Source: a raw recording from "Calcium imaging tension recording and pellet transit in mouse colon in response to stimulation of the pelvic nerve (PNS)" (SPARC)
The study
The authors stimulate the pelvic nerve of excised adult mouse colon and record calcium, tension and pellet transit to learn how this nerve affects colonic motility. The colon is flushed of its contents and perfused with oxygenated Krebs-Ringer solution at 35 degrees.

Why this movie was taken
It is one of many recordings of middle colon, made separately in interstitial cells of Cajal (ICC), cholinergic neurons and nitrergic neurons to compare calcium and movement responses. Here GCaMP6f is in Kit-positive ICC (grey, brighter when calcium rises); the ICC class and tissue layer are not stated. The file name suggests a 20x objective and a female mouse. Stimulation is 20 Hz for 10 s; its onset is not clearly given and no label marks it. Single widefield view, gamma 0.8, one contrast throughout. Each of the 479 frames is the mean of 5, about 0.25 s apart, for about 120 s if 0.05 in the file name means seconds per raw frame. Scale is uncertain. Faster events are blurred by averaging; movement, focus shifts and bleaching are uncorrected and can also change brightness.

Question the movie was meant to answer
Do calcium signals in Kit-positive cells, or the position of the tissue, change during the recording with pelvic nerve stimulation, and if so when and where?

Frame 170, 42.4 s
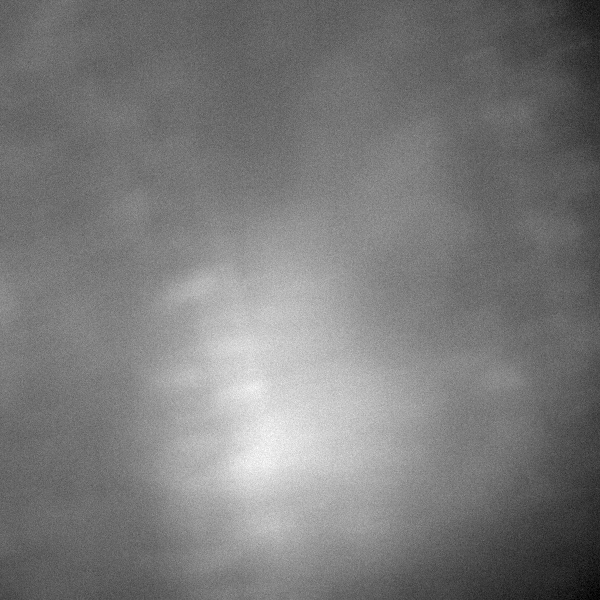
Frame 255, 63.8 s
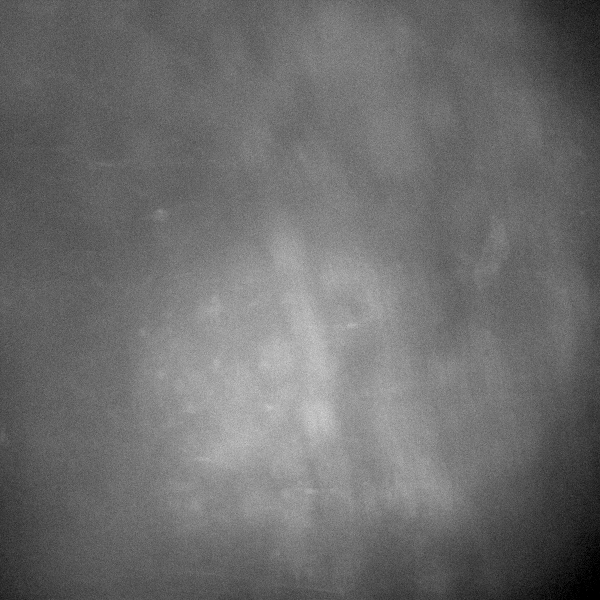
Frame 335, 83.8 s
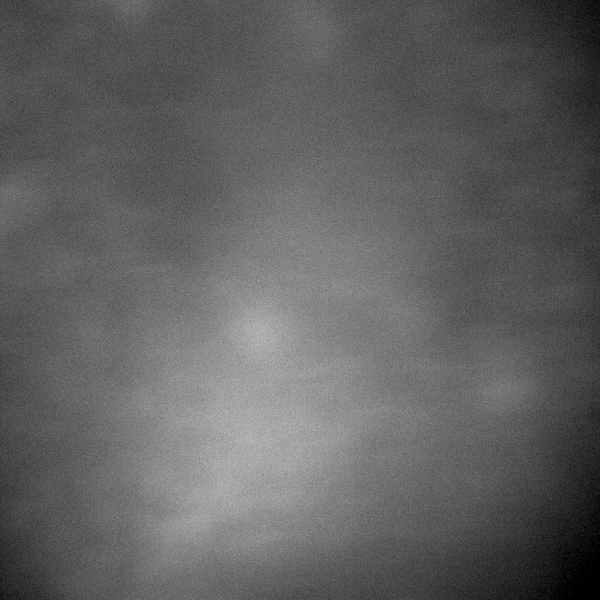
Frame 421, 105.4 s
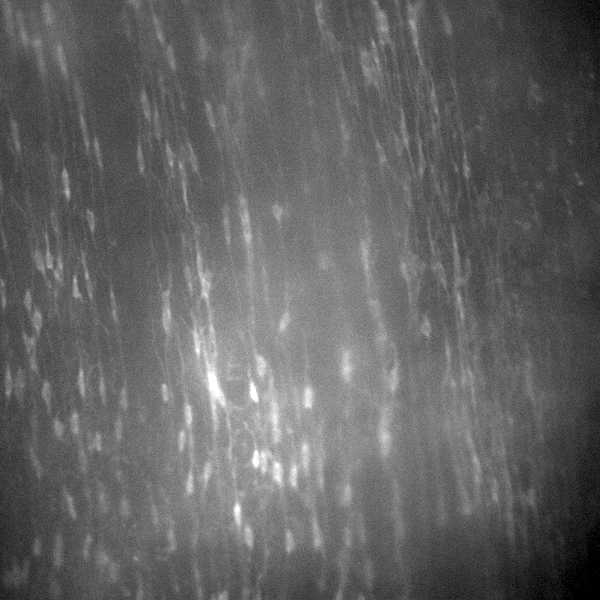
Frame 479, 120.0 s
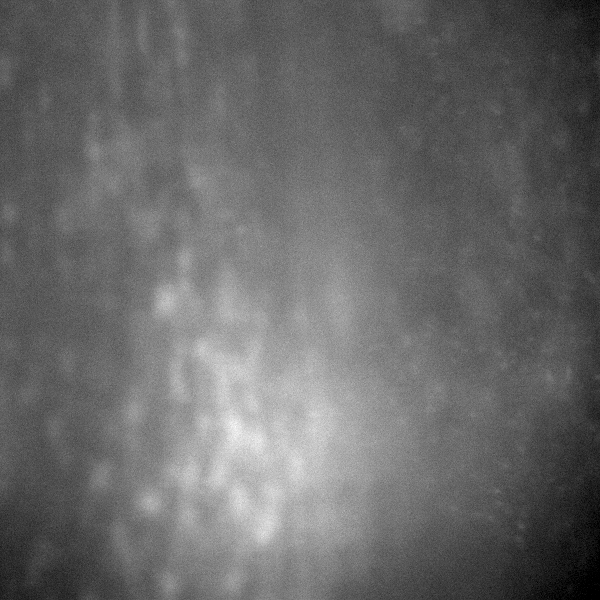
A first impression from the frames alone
The calcium wavefront lies roughly along the ICC strings and travels across them, always from the same flank. Frames: at 92.4 s strings on the entry flank are lit along most of the field length while the centre is dark, and the lit edge is oblique, further advanced at one end. At 105.4 s entry flank and centre are lit; by 106.2 s the far flank is bright and the entry flank has dimmed. Notes report the same entry flank before and after the large excursion. Inference: spread along strings is much faster than spread between them, and the source outside the field did not visibly change sides after the presumed stimulus. The field is too small to exclude a nearly simultaneous front arriving from elsewhere.

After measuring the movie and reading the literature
Colon pacemaker waves cross cell rows, direction varies
Calcium waves sweep sideways across rows of pacemaker cells in the mouse colon about every four seconds, usually from the left in this recording, but one clear wave came in from both sides and other colons showed reversals, so neither a fixed source nor faster spread along the rows is shown.

Two parts of the finding do not stand. 'Always the same flank' is contradicted within this movie: at frames 303-310 both flanks rise first and the middle last, in unregistered brightness as well as registered texture. Faster spread along strings needs a wave starting inside the field, or raw-rate timing; neither was available, and a local isotropy test was uninformative.

What is seen is still clear. Kit-positive cells lie in long, nearly parallel strings, and bands of calcium signal cross them. In the best windows, strings on the left flank light along most of their visible length, then the centre, then the right as the left fades. After removing tissue shift, five late waves run left to right with fronts tilted about 5-20 degrees from the strings, crossing at 60-75 pixels per frame; delay across strings is about 3 to 10 times that along them.

The count is limited. Of 26 wave peaks here, seven fit a plane well, and six of those align with the strings; all seven run left to right. Across four ICC movies 18 of 19 good fits align, but these are 19 of 104 peaks, chosen for being plane. With a looser threshold 32 of 42 align, and only 7 of 14 in one preparation. Entry side is not fixed elsewhere either: one preparation reverses, one lights both flanks first, one runs left early and right later.

Processing could mislead. Each frame averages five, so 0.25 s steps hide fast spread along strings; tissue moves and defocuses, spoiling most early angles. It did not create the best sweeps: raw brightness gives similar direction and speed in two waves, synthetic waves are recovered, and specks are visible before nearby strings light.

Delay along strings reports how a front arrived, not how fast a string conducts, and it changed about threefold between waves in the same tissue. A wide or distant source would look alike.

The simplest account is ordinary pacemaker activity. Median intervals of 15-16 frames give about 15 per minute if frames are 0.25 s. The nearest paper opened, PMC7806270, reports propagating submucosal ICC waves at 14.9 per minute in proximal colon, with activation sequence varying in time. That these cells are submucosal is inference; the record gives no layer, conclusion or stimulus onset, so nerve effects remain untested. What remains new is a front angle and one converging wave in this middle-colon recording. The searches found no such measurement, which does not establish absence.

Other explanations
1. Anisotropic conduction, faster along strings (the reader's inference). For: alignment in well-fitted waves of four preparations, both travel directions. Against: delay along strings only projects how a front came in and changed about threefold in one tissue (0.0013-0.0048); at R2>0.2 ten of 42 waves were not aligned, seven in other3. A local test (squared delay across versus along; isotropic slope -1) gave slopes -0.90, -1.24 and +0.62 with r -0.11, -0.09 and 0.05: uninformative, no support for anisotropy. No wave starting inside the field was identified. About 0.4.
2. Distant, wide or ring-shaped sources giving nearly plane fronts without anisotropy. For: variable tilt, two-sided entry. Against: alignment recurs in four preparations. About 0.5; can coexist with 1.
3. Motion or focus sweep. Makes early and middle angles unreliable; does not explain the best late waves (registration, raw intensity, specks visible before cells light). About 0.05 for those.
4. Nerve stimulation set or kept the direction. Onset unmarked; not testable.

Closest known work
PMC7806270, opened in passages: ICC-SM of mouse proximal colon, Kit-GCaMP6f. Same: rhythmic waves at 14.9 cycles/min propagating through the network with a direction arrow in the Fig. 3 caption, overlapping transients in parallel cells, activation sequence varying over time, dominant pacemaker possibly shifting outside the field. Differs: proximal colon, no nerve stimulation; passages read give no speed along versus across cells and no front angle. Figures not viewed. Left as new: only the measured front angle and the converging fronts in middle colon.
Not opened (search openings only): PMC6416298, nitrergic suppression of proximal colon ICC calcium; PMC11458798, calcium waves in embryonic gut mesenchyme; PMC4740389, oscillator model of an ICC network.

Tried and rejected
The local isotropy test was uninformative. Unregistered fits gave wrong string axes (-44, -71 deg) in moving windows. Automatic plane fits failed R2>0.4 for 85 of 104 peaks, with shifts up to about 200 px. Strip lags were at or barely above null early and late in this movie. First registration call failed. Focus sweep as the whole explanation rejected for the best waves. Before/after-stimulus angle comparison could not be run: onset unknown, early windows too mobile. Raw-frame-rate maps could not be run: only 5-frame means are available.

